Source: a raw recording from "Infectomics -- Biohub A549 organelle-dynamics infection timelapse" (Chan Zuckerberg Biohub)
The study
Live A549 human lung adenocarcinoma cells carrying a fluorescent reporter and, in most wells, a viral-infection sensor are filmed in 3D on a label-free and light-sheet microscope (Mantis). With this marker the archive holds uninfected (12 fields), Zika MOI 5 (6) and dengue MOI 5 (12) recordings, collected to follow organelles and infection over time.

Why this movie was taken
It is one uninfected control field (well B4; no virus or vehicle added), for comparison with infected wells. Top panel: fluorescence, green = G3BP1 (cytosolic; gathers in stress granules), magenta = mCherry infection sensor. From general knowledge, not the record, such sensors are anchored in the endoplasmic reticulum and move to the nucleus when cut by the viral protease. Bottom panel: label-free phase of the same field, one plane. 44 frames, 27.6 min apart, 4 to 23.8 h after the other wells were infected (taking the archive's time as the first frame); 0.183 µm per pixel. Fluorescence is a projection that may not span the whole cell depth, at gamma 0.7 and fixed contrast; the brightest parts can saturate. Bleaching, drift and focus are uncorrected. Other B4 fields may overlap this one.

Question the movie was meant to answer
Without virus, how do G3BP1 distribution, sensor location and cell appearance behave over about 20 h?

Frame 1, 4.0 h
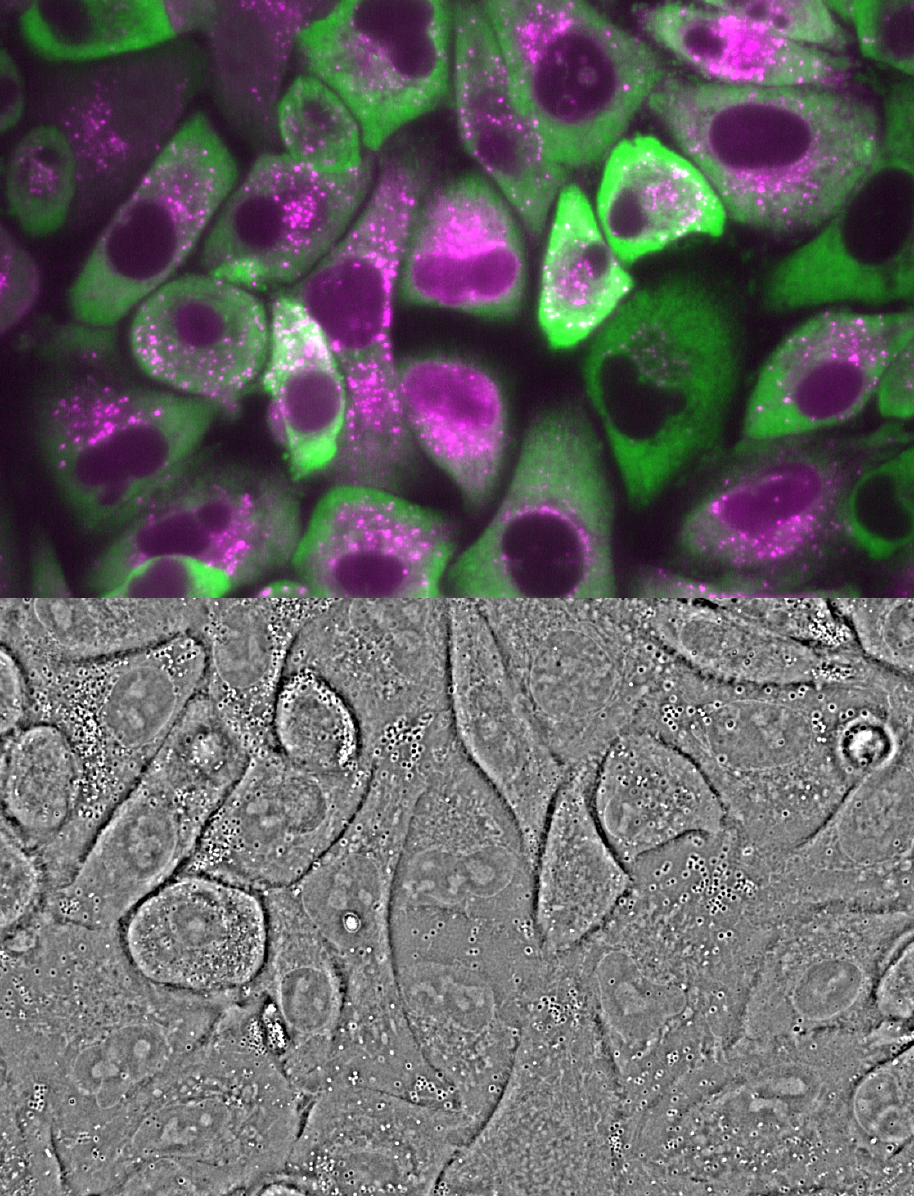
These are A549 lung adenocarcinoma cells growing as a nearly confluent epithelial sheet without virus. G3BP1 is an RNA-binding protein that normally stays dispersed in the cytosol. When stress stalls translation, it condenses with untranslated mRNA into stress granules, a response that flaviviruses are known to manipulate. The sensor should stay anchored in ER membrane until a viral protease releases its mCherry part to the nucleus. This well asks how much either reporter changes without virus.

At this point the cells look unstressed: G3BP1 fills the cytoplasm smoothly and is excluded from nuclei, with no clear granules. Its level varies widely, and a few small, compact cells are very bright, probably from unequal expression and greater thickness. Pale spots in them coincide with sensor puncta, so they need not be stress granules.

The sensor is not simply reticular. Many cells concentrate it in juxtanuclear puncta, probably lysosomes, where mCherry resists degradation. Two neighbouring central cells, one with a bilobed nucleus, also carry clear nuclear signal. Since no virus was added, this suggests background cleavage or mislocalised sensor, so nuclear mCherry alone cannot prove infection. Phase shows intact nuclei with prominent nucleoli and cytoplasm rich in small granules, probably lipid droplets and vesicles, consistent with living interphase cells.

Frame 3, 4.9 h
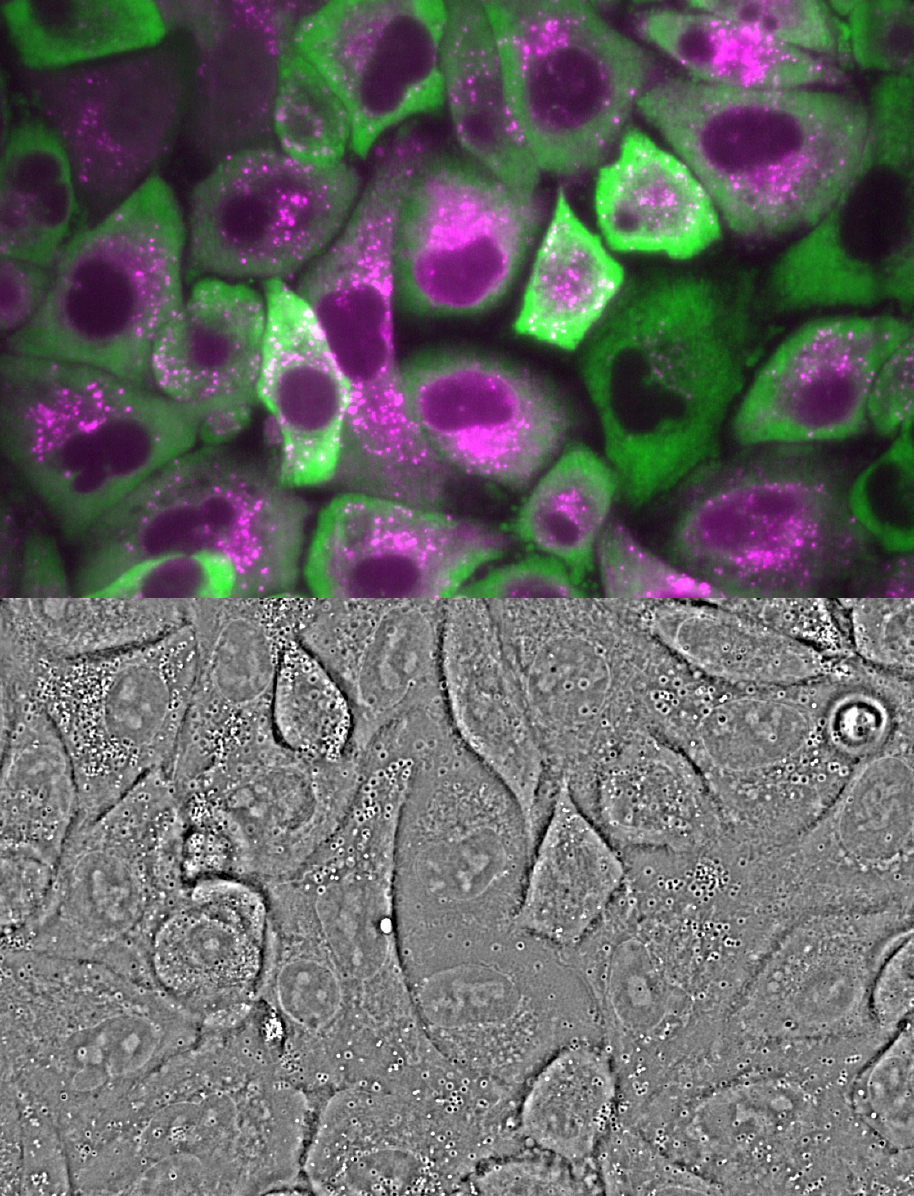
The sheet is remodelling as uninfected epithelium does, and one cell has probably divided. The large spread cell low in the centre, with an intact nucleus at 4.0 h, pulled in its cytoplasm; by 4.5 h a rounded cell lay at the lower edge. Now a small cell with its own nucleus and G3BP1-containing threads, probably retraction fibres, sits there, with another compact cell just below. This fits mitotic rounding and two daughters, but the edge hides the separation, so retraction of one cell beside a neighbour remains possible.

The lower of the two cells with nuclear sensor has spread into the vacated space, sending out a broad, thin lamella. Its nuclear signal has fallen by about a quarter since 4.0 h and its neighbour's by about 15%, while the sensor over the whole sheet is unchanged. That is the opposite of progressing infection; dilution or a change of focus as the cells spread could explain it, or turnover of free mCherry. The upper one's bilobed nucleus has become more compact, so that shape was changeable.

G3BP1 stays dispersed even in cells changing shape, so this movement does not visibly trigger stress granules.

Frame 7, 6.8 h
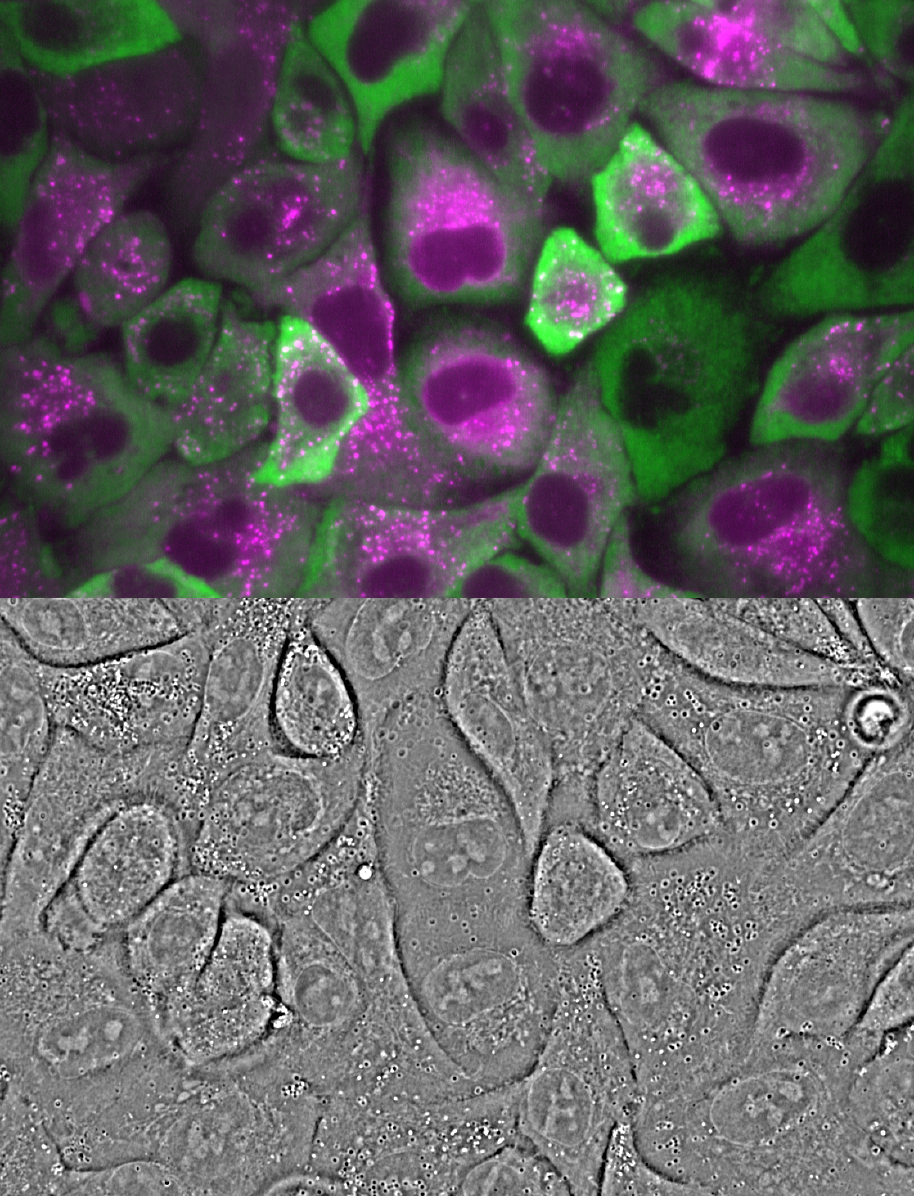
The presumed daughter low in the centre is re-entering interphase, which strengthens the division reading. It flattened and spread between neighbours by about 5.4 h, its G3BP1 dimmed as it thinned, and its small nucleus enlarged markedly. Nuclear import and chromatin decondensation probably drive that growth, as expected in early G1.

Elsewhere the sheet keeps rearranging. The very bright, pointed G3BP1 cell retracted its tip by 5.8 h and became compact. On the left, two overlapping cells are sliding apart: one nucleus moves out while the sensor-rich partner stays below. Above them, a large spread cell contracted abruptly between 6.3 and 6.8 h and lost its clear dark nuclear outline. This could be mitotic rounding, though retraction with overlap is possible.

G3BP1 stays dispersed throughout. Nuclear sensor in the two central cells keeps declining and is now roughly 30% below its 4.0 h level, while the sheet as a whole has dimmed by less than a tenth. Progressive release to the nucleus is therefore not supported, and bleaching alone is too small an explanation; the free mCherry held there is probably being diluted or degraded, although spreading and focus can contribute.

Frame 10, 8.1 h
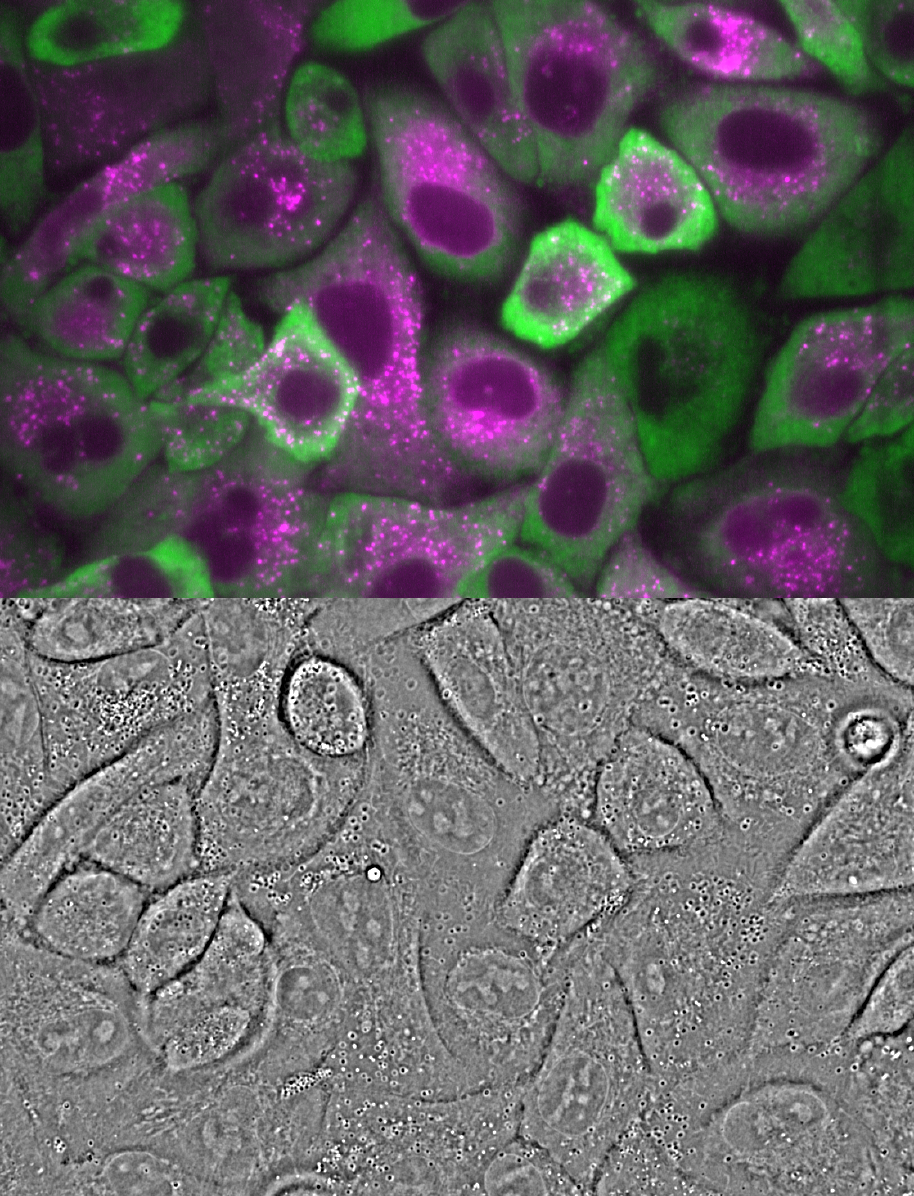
The rounded cell on the left has divided, so the earlier contraction was mitotic rounding. It was a single rounded body at 6.8 h, two small round cells by 7.2 h, and by 7.7 h both daughters were flattening against each other; at 8.1 h they are spread interphase-like cells. Both inherited sensor puncta, but the upper daughter appears to hold more, probably because organelles such as lysosomes are shared out by chance. G3BP1 stays diffuse through rounding, division and respreading. A sensor-rich neighbour has meanwhile extended alongside the upper daughter.

The bright G3BP1 cell left of centre repolarises: it withdraws its lower tail while sending a process among its neighbours, and sensor puncta enter that process, probably on microtubules.

In the two central cells with nuclear sensor, the upper nucleus loses its indentation and becomes a smooth oval as its cell elongates, while the lower cell becomes more compact. The lower nucleus now holds roughly 40% less mCherry than at 4.0 h, about 0.7 of the level in the cytoplasm around it. The strong early signal was thus a fading state rather than a fixed background, and nothing suggests new cleavage.

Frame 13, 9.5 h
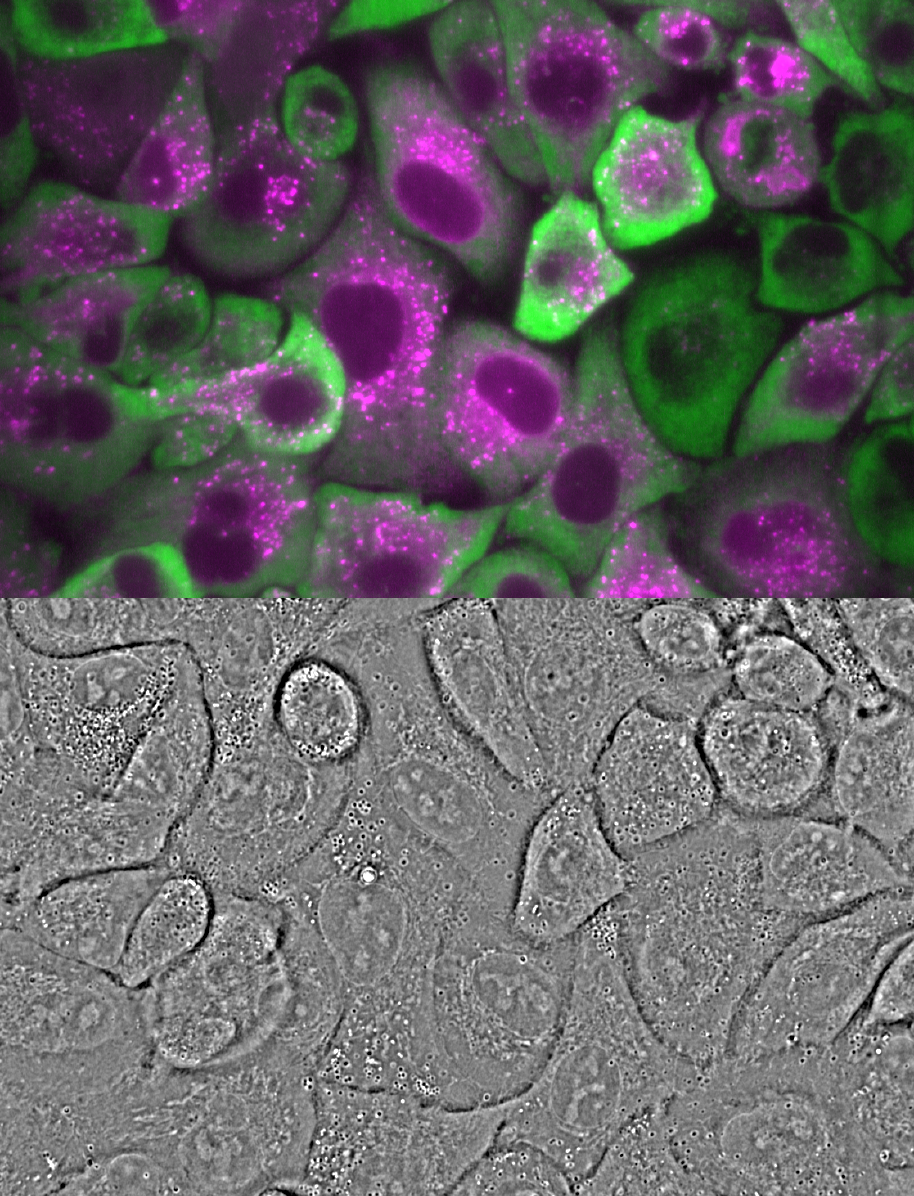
A cluster of neighbours on the right side of the sheet is moving through mitosis, so these uninfected cells remain strongly proliferative. The sensor-rich elongated cell near the upper edge rounded by 8.6 h, split into two by 9.1 h, and its daughters are now separating. The G3BP1-filled cell at the right edge had already lost its nuclear shadow at 8.1 h. By 8.6 h it was two small cells, one with a slit-like gap, probably condensed chromatin excluding G3BP1. Those daughters have since rebuilt round, enlarging nuclei and respread.

The large cell between these divisions contracted by 9.1 h and is now round. G3BP1 occupies much of its former nuclear area while sensor puncta stay peripheral, which suggests nuclear envelope breakdown with organelles excluded from a spindle. The adjacent very bright G3BP1 cell has also lost its nuclear shadow; it may be entering mitosis, or thick cytoplasm may hide the nucleus.

G3BP1 forms no clear granules, and the two central nuclei show no obvious sensor increase.

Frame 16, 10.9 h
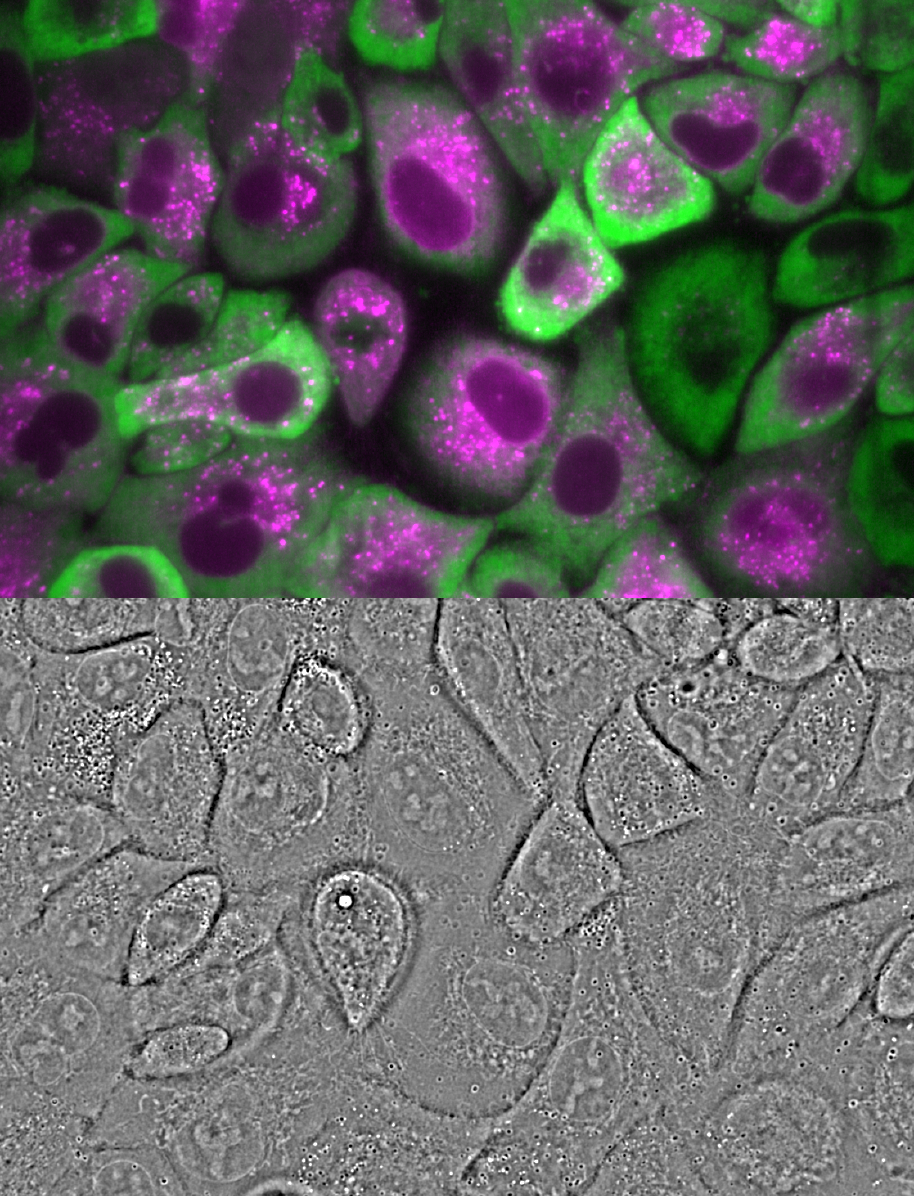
The round cell on the upper right was indeed in mitosis. By 10.0 h it had become two small daughters, and by 10.9 h both have rebuilt large nuclei that exclude G3BP1 and spread between their neighbours. One of these nuclei is curved, a shape common in early G1.

A second cell is now probably entering mitosis. The large flat cell beside the two with nuclear sensor kept its broad nucleus through 10.4 h, then pulled in to a small teardrop by 10.9 h. Its smooth nuclear outline is gone, and sensor puncta ring a small central patch low in both reporters, perhaps condensed chromosomes excluding protein. The tapered end is probably an adhesion not yet released. Retraction from damage is still possible until it divides.

The very bright G3BP1 cell has neither rounded nor divided, so my suggestion of mitosis there is weakened; thick cytoplasm probably hides its nucleus. G3BP1 stays free of clear granules, and nuclear sensor persists in the two central cells without a sustained rise.

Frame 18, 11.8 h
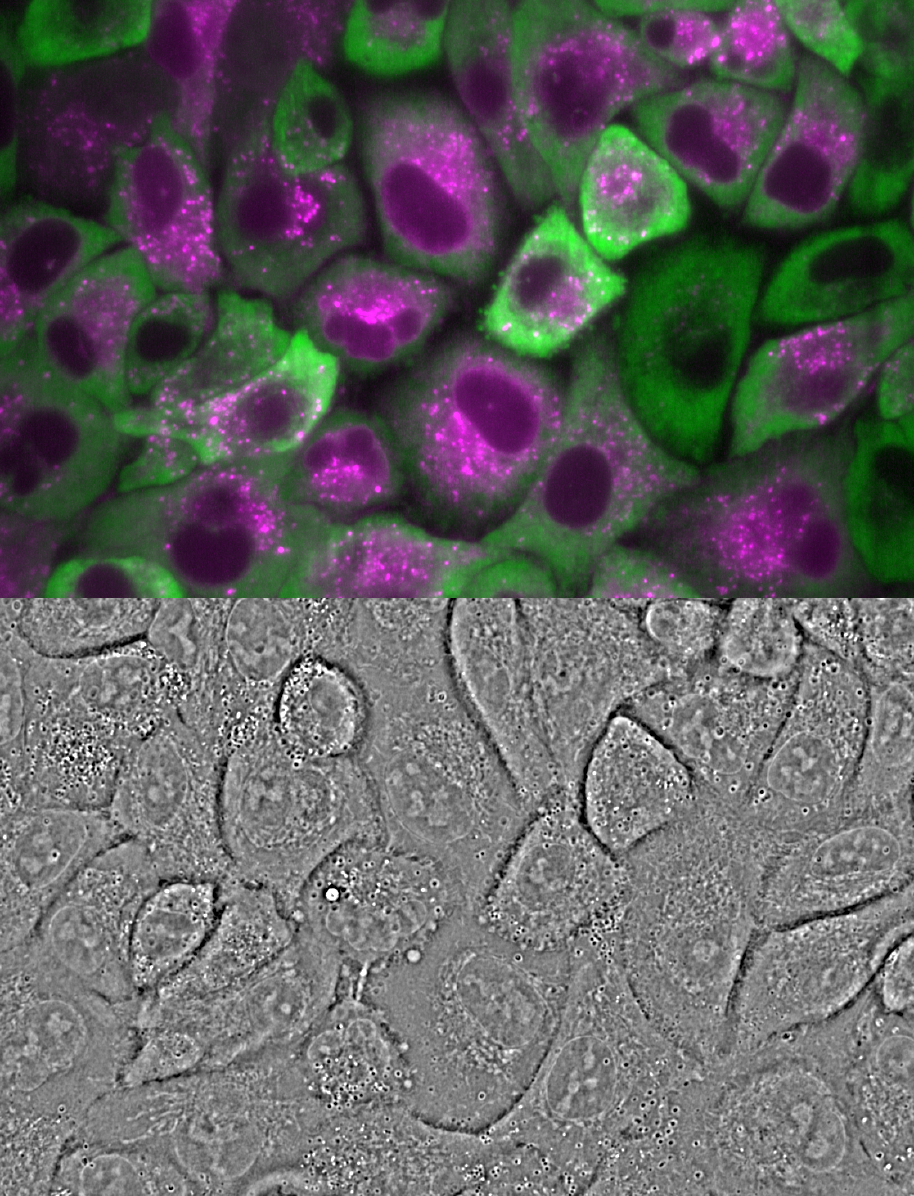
The teardrop cell has divided, which settles the earlier doubt in favour of mitosis over damage. By 11.4 h it was two rounded daughters, the upper one larger, joined by a thin strand that is probably an intercellular bridge. By 11.8 h both have flattened and spread, with short strands still between them; these could be the bridge remnant or retraction fibres.

Each daughter has rebuilt a lobed nucleus, the upper one with about three lobes. Chromosome groups probably reformed envelope unevenly and may smooth out as G1 proceeds, though missegregation is possible. Sensor puncta cluster on the side of each nucleus facing away from the sister, probably around the centrosome.

Both new nuclei hold clear diffuse mCherry, whereas the mitotic chromosome patch was dark. Nuclear import of free mCherry after mitosis could explain this without viral protease.

The lower very bright G3BP1 cell now bears small surface protrusions while its neighbour compacts, but G3BP1 forms no clear granules.

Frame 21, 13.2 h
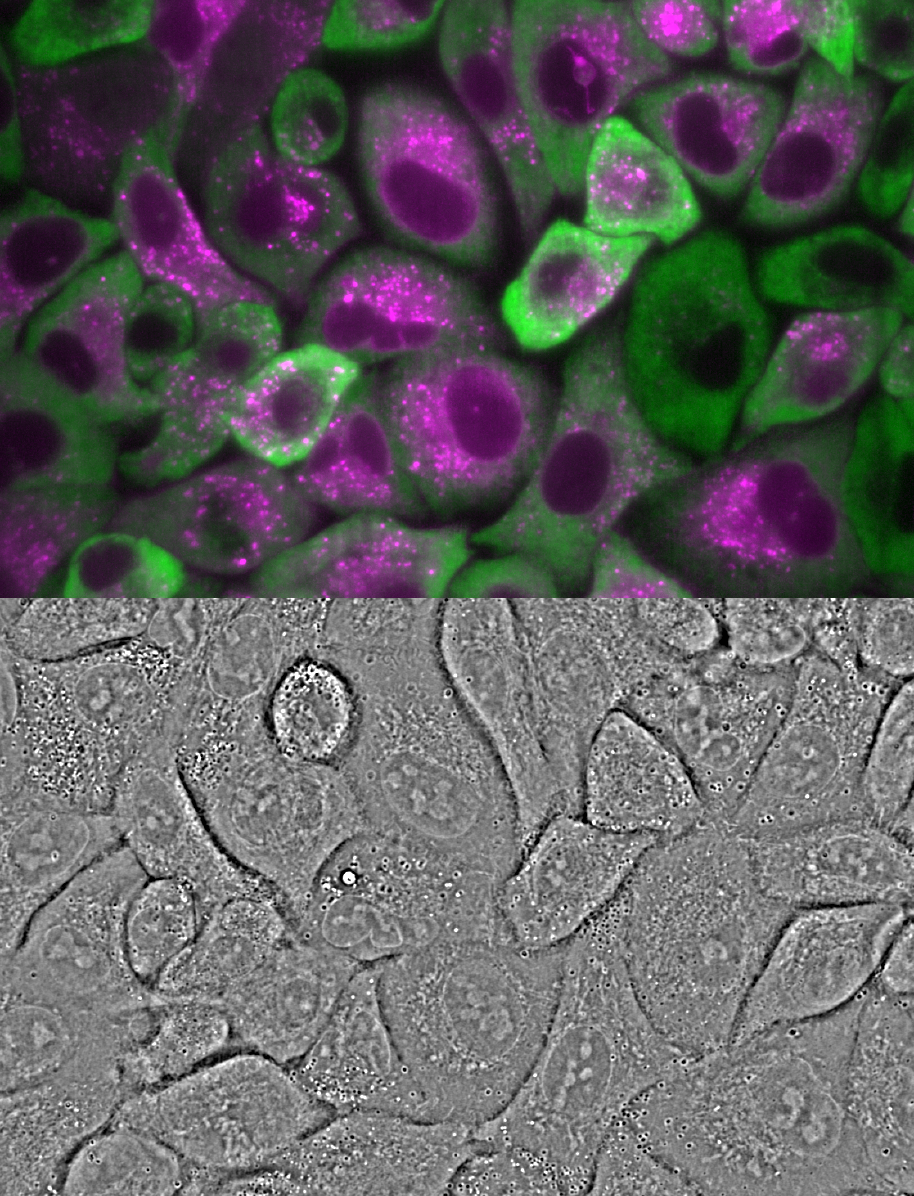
The daughters of the teardrop cell are settling into interphase, but their nuclei have not smoothed into ovals, so my expectation that G1 would soon round them is weakened. The upper daughter widens while its lobes line up along one side, and phase also shows the indented nucleus; the lower daughter spreads into a gap and keeps two main lobes. Uneven envelope reassembly or missegregation could explain this. In the upper daughter, sensor puncta loosen from their tight juxtanuclear cluster, probably as the endolysosomal system redistributes during spreading.

A large cell at lower left is probably entering mitosis. Its nucleus was distinct through 12.7 h, but by 13.2 h G3BP1 fills much of that area around a small irregular dark patch, the cell has contracted, and phase shows no clear nucleus.

The lower central bright G3BP1 cell loses its small surface protrusions by 12.7 h and extends under its neighbour, while the left one withdraws its long tail. G3BP1 remains free of clear granules, and nuclear sensor shows no obvious rise.

